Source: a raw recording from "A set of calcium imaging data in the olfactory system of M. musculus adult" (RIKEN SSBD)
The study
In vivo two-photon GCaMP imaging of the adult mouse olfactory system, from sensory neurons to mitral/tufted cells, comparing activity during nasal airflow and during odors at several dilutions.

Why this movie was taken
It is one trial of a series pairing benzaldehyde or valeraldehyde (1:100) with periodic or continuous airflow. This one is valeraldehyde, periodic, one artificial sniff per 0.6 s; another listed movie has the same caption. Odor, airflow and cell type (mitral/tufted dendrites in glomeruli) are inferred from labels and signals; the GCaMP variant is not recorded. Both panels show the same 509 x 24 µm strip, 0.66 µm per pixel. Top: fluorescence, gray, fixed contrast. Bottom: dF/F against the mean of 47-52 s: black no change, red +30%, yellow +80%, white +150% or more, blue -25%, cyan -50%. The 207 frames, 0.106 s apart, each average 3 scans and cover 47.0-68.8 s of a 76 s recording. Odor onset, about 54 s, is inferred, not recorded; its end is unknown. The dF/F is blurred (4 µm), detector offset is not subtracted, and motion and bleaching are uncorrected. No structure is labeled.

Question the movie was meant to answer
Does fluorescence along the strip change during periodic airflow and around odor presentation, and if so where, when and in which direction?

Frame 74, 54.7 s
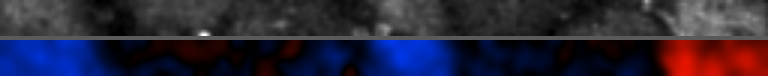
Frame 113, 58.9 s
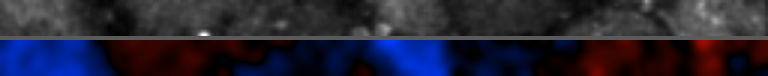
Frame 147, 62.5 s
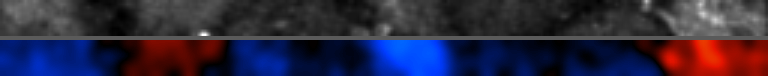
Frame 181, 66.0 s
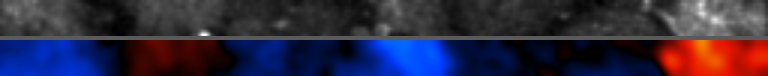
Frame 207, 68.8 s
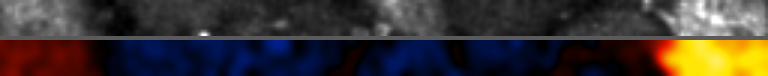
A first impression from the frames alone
After-response skips about one sniff, then grows beyond the odor response. Seen: pulsing near 65% stops after 60.3 s. The territory sinks to about 24% below average near 61.3 s, missing the sniff that other glomeruli follow. It then restarts at about 45% (61.6 s), reaches about 75% (62.2 s) and 85-90% by 64-66 s, and is still at 75-80% at the end. Inference: residual odor that simply washes out should weaken from sniff to sniff, so the build-up suggests recovery from inhibition, slow receptor-cell signalling or rebound in external tufted cells, with airflow acting as a gate. A brief pause followed by stronger firing could also come from receptor cells leaving a saturated or depolarization-blocked state as odor falls; nothing here tests that. Offset time is inferred, not recorded.

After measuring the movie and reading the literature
Glomerulus skips one sniff, then resumes after odor
When valeraldehyde pulses seem to end, one glomerulus in a mouse's olfactory bulb nearly misses one air pulse that its neighbors follow, in 2 of 2 periodic-air trials, and then pulses for at least seven seconds, reaching higher signal levels than during the odor although each pulse is about the same size.

What cannot be tested comes first. There is no odor trace, offset is inferred, and receptor axons were not imaged, so the cause stays open. All six movies show one field in one animal.

What is seen: in 2 of 2 periodic valeraldehyde trials, the end glomerulus nearly misses one sniff when the odor pulses apparently end. Two neighbors still follow that air pulse (rises 0.44-0.53), while the end glomerulus makes a bump of 0.13-0.18 against at least 0.35 for any clean-air sniff. It then pulses to the end of the excerpt. Silence followed by some after-response appears in 5 of 6 movies counting the main one; continuous-air benzaldehyde lacks the after-response.

One measurement went against the finding and narrows it. Peaks after odor exceed those during odor in 2 of 2 periodic valeraldehyde trials (1.31-1.45 against 0.98-1.19; 1.54-1.74 against 1.23-1.42), but the rise at each sniff is nearly the same (1.18 against 1.105; 1.245 against 1.22) and is full at the first after-sniff. The apparent growth is mostly recovery of the trough. With benzaldehyde the rise is smaller after odor in 2 of 2 periodic trials, and there two of the neighbors also lose the gap sniff, so the pause is not specific to this glomerulus under that odor.

Timing gives a firmer regularity. Relative to a neighbor, the upstroke comes earlier by about 130-180 ms during odor and returns to within about 30-90 ms of clean-air timing afterwards, in 4 of 4 periodic trials. Values are interpolated between frames 106 ms apart. Such an advance may be the source study's own subject.

Averaging three scans cannot erase a 0.6 s sniff, and motion and clipping are too small. The excerpt hides when the activity ends.

I favor residual odor at falling concentration, after brief suppression (about 60%). Later activity lasts longer in periodic than continuous air, as slower flushing would predict, but on one continuous trial per odor. Against it, the response barely declines over 7 s, and continuous-air benzaldehyde shows none. An internal rebound (20%), a lasting gain in airflow sensitivity (10%) and an unrecorded second odor delivery (10%) remain. Since recovery from suppression with lingering odor can give the same sequence, the first reader's argument against washout fails, though inhibition remains possible.

Nearest known work that I opened is PMC3578271, with OFF and rebound responses in single juxtaglomerular cells; PMC11908152 gives non-monotonic glomeruli. What is left as new is the skip, resumption and phase return in one glomerulus. The source paper, probably Iwata et al. 2017, was not available. This is a modest, repeatable case of a known kind.

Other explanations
1) Internal rebound or OFF response without residual odor, about 20%. For: dip below baseline before the return in 4 of 4 periodic trials; Val_37 rebounds without periodic air; OFF and rebound responses exist in juxtaglomerular cells (PMC3578271). Against: lasts over 7 s in step with airflow; absent in 1 of 1 continuous benzaldehyde trial despite strong odor drive (mean 1.89).
2) Lasting gain in the response to airflow itself, about 10%. For: near clean-air timing, and per-sniff rise about 2.5-4 times baseline (1.18 against 0.475; 1.245 against 0.436; 1.28 against 0.32; 1.31 against 0.41). Against: Val_37 rebounds without periodic air; C shrinks after odor (0.59 to 0.35), so no general gain.
3) Delivery artefact (second puff, dead volume), about 10%. For: no stimulus record; gap timing is alike in 2 of 2 valeraldehyde periodic trials; in benzaldehyde L and C also lose the gap sniff. Against: G460 and G125 stay driven in the same benzaldehyde gap; no second End response in Bz_34. A weak second valeraldehyde pulse seen by End alone is not excluded.
4) Receptor depolarization block: not separable from the favoured account. Against block during odor: End follows every odor sniff measured (6 of 6 in each periodic trial).
5) Motion, clipping, display: do not explain it. Averaging three scans (0.106 s) cannot delete a 0.6 s sniff. The excerpt ends at 68.8 of 76 s, so the end of the after-response is unseen.

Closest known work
Nearest: PMC3578271 (opened by passages): mouse juxtaglomerular neurons with calcium OFF responses locked to odor offset, and inhibited cells of which 4 of 7 fired above prestimulus level after odor. Same: offset excitation and rebound. Different: single cells; here a glomerulus excited during odor skips about one sniff and resumes. Left as new: that sequence with phase return, in one glomerulus.
PMC11908152 (opened by passages): mitral/tufted glomeruli whose response drops at high concentration, explained by inhibition. Supplies part of the favoured mechanism. Steady concentrations; a word search for offset, rebound and post-odor found nothing.
PMC6397952 (opened by passages): mitral/tufted cells that respond to concentration decreases across sniffs; spikes, no skip seen in the passages.
PMC8127944 (opened by passages): includes 1 s after a plume because of rebound excitation in tufted cells.
PMC6597857 (opened by passages): artificial inhalation imaging, no offset effect in the passages.
PMC5960692 (abstract only): odor-specific post-stimulus calcium in Drosophila.
From memory, not tested: Patterson et al. 2013 on an odor 'afterimage' in the bulb; not returned by search.

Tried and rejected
Rejected: growth beyond the odor response as a stronger per-sniff response (rise 1.105 against 1.18, and 1.22 against 1.245; full from the first after-sniff). Rejected: a gap specific to End under both odors (L and C also fail in benzaldehyde). Rejected: the inference that a build-up rules out washout, since most of it is recovery of the trough. Motion, clipping, a missed air pulse in valeraldehyde. Dendritic maps (0.92 odor/after) are uninformative because both follow resting brightness (0.78, 0.88). A fixed-window gap failed for Bz_35, which runs about 0.5 s late; sniff-by-sniff values used instead.

